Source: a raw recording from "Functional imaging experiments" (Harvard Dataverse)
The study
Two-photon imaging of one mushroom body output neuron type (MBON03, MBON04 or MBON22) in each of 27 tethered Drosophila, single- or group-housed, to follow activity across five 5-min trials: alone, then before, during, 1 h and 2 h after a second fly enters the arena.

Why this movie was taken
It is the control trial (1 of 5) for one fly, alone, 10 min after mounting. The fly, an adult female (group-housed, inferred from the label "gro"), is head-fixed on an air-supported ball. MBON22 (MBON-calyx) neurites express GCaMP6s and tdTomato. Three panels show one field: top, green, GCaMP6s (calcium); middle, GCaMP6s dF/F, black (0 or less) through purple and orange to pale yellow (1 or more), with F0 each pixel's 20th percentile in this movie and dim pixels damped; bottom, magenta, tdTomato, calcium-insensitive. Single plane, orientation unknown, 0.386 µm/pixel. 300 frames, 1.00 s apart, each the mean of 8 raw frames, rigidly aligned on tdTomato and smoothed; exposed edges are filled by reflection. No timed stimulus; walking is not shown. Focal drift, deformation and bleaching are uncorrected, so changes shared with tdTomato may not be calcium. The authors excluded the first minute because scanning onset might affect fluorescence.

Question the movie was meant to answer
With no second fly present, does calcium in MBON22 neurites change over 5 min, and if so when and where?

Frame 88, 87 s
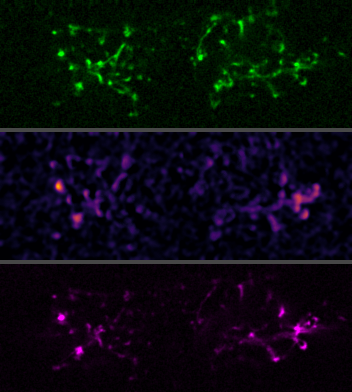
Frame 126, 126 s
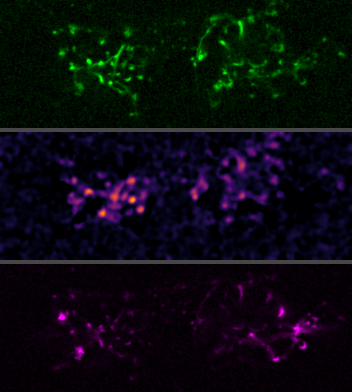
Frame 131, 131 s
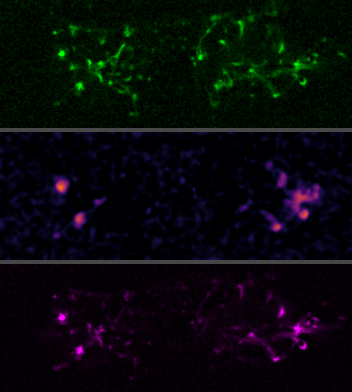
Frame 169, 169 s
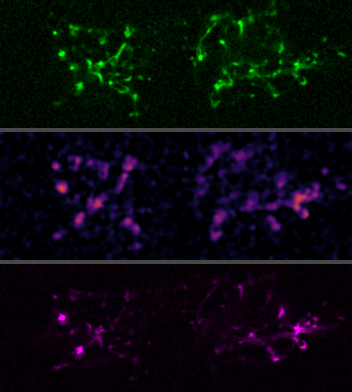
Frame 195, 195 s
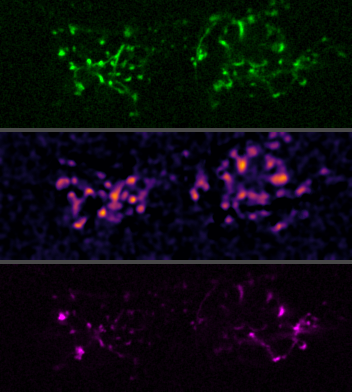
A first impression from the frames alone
Labelled neurites split into two sets with nearly independent calcium, each synchronous across the two groups. In the sheets the outer swellings of the smaller group and the thick branch of the larger one are bright together at 131-146 and 197-206 s, and dark together at 120, 223-240 and 265-274 s. tdTomato there stays bright throughout. The other neurites keep a nearly flat GCaMP6s/tdTomato ratio apart from one episode. My earlier measurements gave r = 0.97 between groups for the outer set, 0.93 for the rest and about -0.3 between sets. The sets also differ in resting GCaMP6s relative to tdTomato. Inference: the line labels two cells (perhaps one is not MBON22), or MBON22 has electrically separate compartments such as dendrite and output branches. A whole-field MBON22 trace would then mix two signals, which matters for any social-response comparison.

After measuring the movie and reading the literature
Two independent calcium signals in one labelled field
In one fly, recorded five times, fibres labelled as a single neuron type split into two interwoven sets whose calcium varies almost independently, one of them tightly in step on both sides of the field, so an average over the field mixes two signals, most simply those of two cells.

Not tested: cell identity. There was no z-stack, single-cell label, second fly or walking record, and the source article was not found. What follows concerns one fly in five trials.

Seen. Fibres labelled as one output neuron type, MBON22, form two interwoven populations. The outer swellings and a thick right-hand branch carry about five times more tdTomato, for similar GCaMP6s, than the remaining neurites. Activity alone separates them: 78 of 78 tdTomato-rich regions and 170 of 172 others resemble their own set in the opposite group, and clustering without colour gives the same split (AUC 0.99-1.0).

The tdTomato-rich set swings over tens of seconds, left and right together (r 0.94-0.98, no lag). Neighbours from different sets, under 8 um apart, do not share this: none of 44 pairs is as correlated as the typical distant pair within the set. Between sets the average correlation is near zero after the first minute (shift p 0.52-0.82). Before that it is erratic (-0.76 to 0.45).

The second set is less certain. It is nearly flat apart from dips, but bleed-through may flatten it, and unmixing raises its variation. Its left-right agreement ranges from 0.39 to 0.97, so it may hold more than one source.

Could processing create this? Focus shifts dominate raw green and explain some striking dF/F frames. Averaging and smoothing blend neighbours, which would hide a split rather than make one; the split survives tdTomato regression and needs no added temporal smoothing.

Inferred. Two cells fit best. Along the thick branch the colour ratio rises and falls, and a two-source mixture predicts local activity (r 0.91-0.98 in three trials). One compartmentalised cell remains possible. Aso 2014 reports bilateral crepine terminals for MBON-calyx, so left and right MBON22 would each reach both groups. Spacing and heavier right-hand tdTomato fit; the lateral position of the same set on both sides and the large reporter difference do not. An off-target cell is nearly as plausible.

Consequence for this fly: in three trials fast changes in whole-field green follow the tdTomato-rich set (r 0.80-0.94), in alone and 2 h more the other (0.78, 0.65), while the plane shifts between trials. Differences between social epochs could partly reflect which set was sampled. Tracing both sets to cell bodies would decide.

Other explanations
(a) MBON22 plus an unrelated off-target cell, about 35%. For: different reporter ratio and dynamics. Against: nothing here; driver line not in the record.

(b) One neuron with separate compartments, about 14%. For: thick tdTomato-rich trunk versus finer neurites; GCaMP and tdTomato could be sorted differently. Against: 5-fold step rather than gradient, non-monotonic G/R along the branch, independence at under 8 um with synchrony across about 60 um.

(c) Focus, motion or processing, about 3%. For: it dominates raw green, and the movie is frame-averaged, rigidly aligned and smoothed. Against: 5 tdTomato components explain 8-22% of low-set ratio variance; without added temporal smoothing low-set left-right r is still 0.88-0.99.

(d) Green bleed-through hiding high-set calcium. For: high-set R covaries with G (r 0.72-0.89), and removing assumed bleed-through raises high-set SD (alone 0.075 to 0.11-0.15; 2 h 0.031 to 0.046-0.071, where it can exceed the low set). Against it as cause of the split: low-set left-right r stays 0.94-0.99, between-set r -0.20 to 0.11. So "nearly flat" is less certain than "independent".

(e) High set tonically high with dips: negative skew in 3 of 5 trials (-1.75, -0.88, -0.68), slightly positive in 2. Not established.

(f) More than two cells in the high set: its weak pairwise r (0.27-0.56) may be noise or mixture; near and distant pairs are alike. Not resolved.

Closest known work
PMC4273437 (Aso 2014, passages opened) is nearest: MBON-calyx dendrites in calyx, pedunculus and lateral horn, terminals bilateral in crepine. Same: cell type, and an anatomy that could place two homologues in one field. Differs: anatomy only. Left as new: two independent calcium time courses in interleaved neurites of an MBON22-labelled field.

PMC6063995 (Zheng 2018, passages opened): MB-CP1 traced by EM; no activity.

PMC7909955 (Li 2020, passages opened): MBON22 in the connectome; no activity.

PMC7541083 (localised APL inhibition; abstract opening only): precedent for compartmentalised activity in one mushroom body neuron, rival (b); another cell.

PMC12889419 (larval left-right integration; abstract opening only): lateralised odour responses in larvae; different stage and question.

PMC10945696 and PMC11778931 (driver papers, term searches): first had no match for MBON22 or calyx; passages returned from the second do not mention MBON22.

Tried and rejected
Focus as sole cause: rejected (5-component tdTomato regression), though it dominates raw green. Circular choice of sets: rejected (clustering on activity alone; opposite-group templates). True anticorrelation: not supported after frame 60; unstable before it. Spatial spread of light between neighbours: rejected as cause, since close low-high pairs stay uncorrelated. Dim-red noise as cause of the low-set swings: rejected, tdTomato-matched low-set CV exceeds high-set in 5 of 5 trials. Bleed-through as cause of independence: rejected by unmixing, not as cause of flatness. A smooth G/R gradient along the thick branch, suggested by the maps in a check: not borne out by the profile. Left-right lag: none at 1 s. A check failed and was rerun as a check.

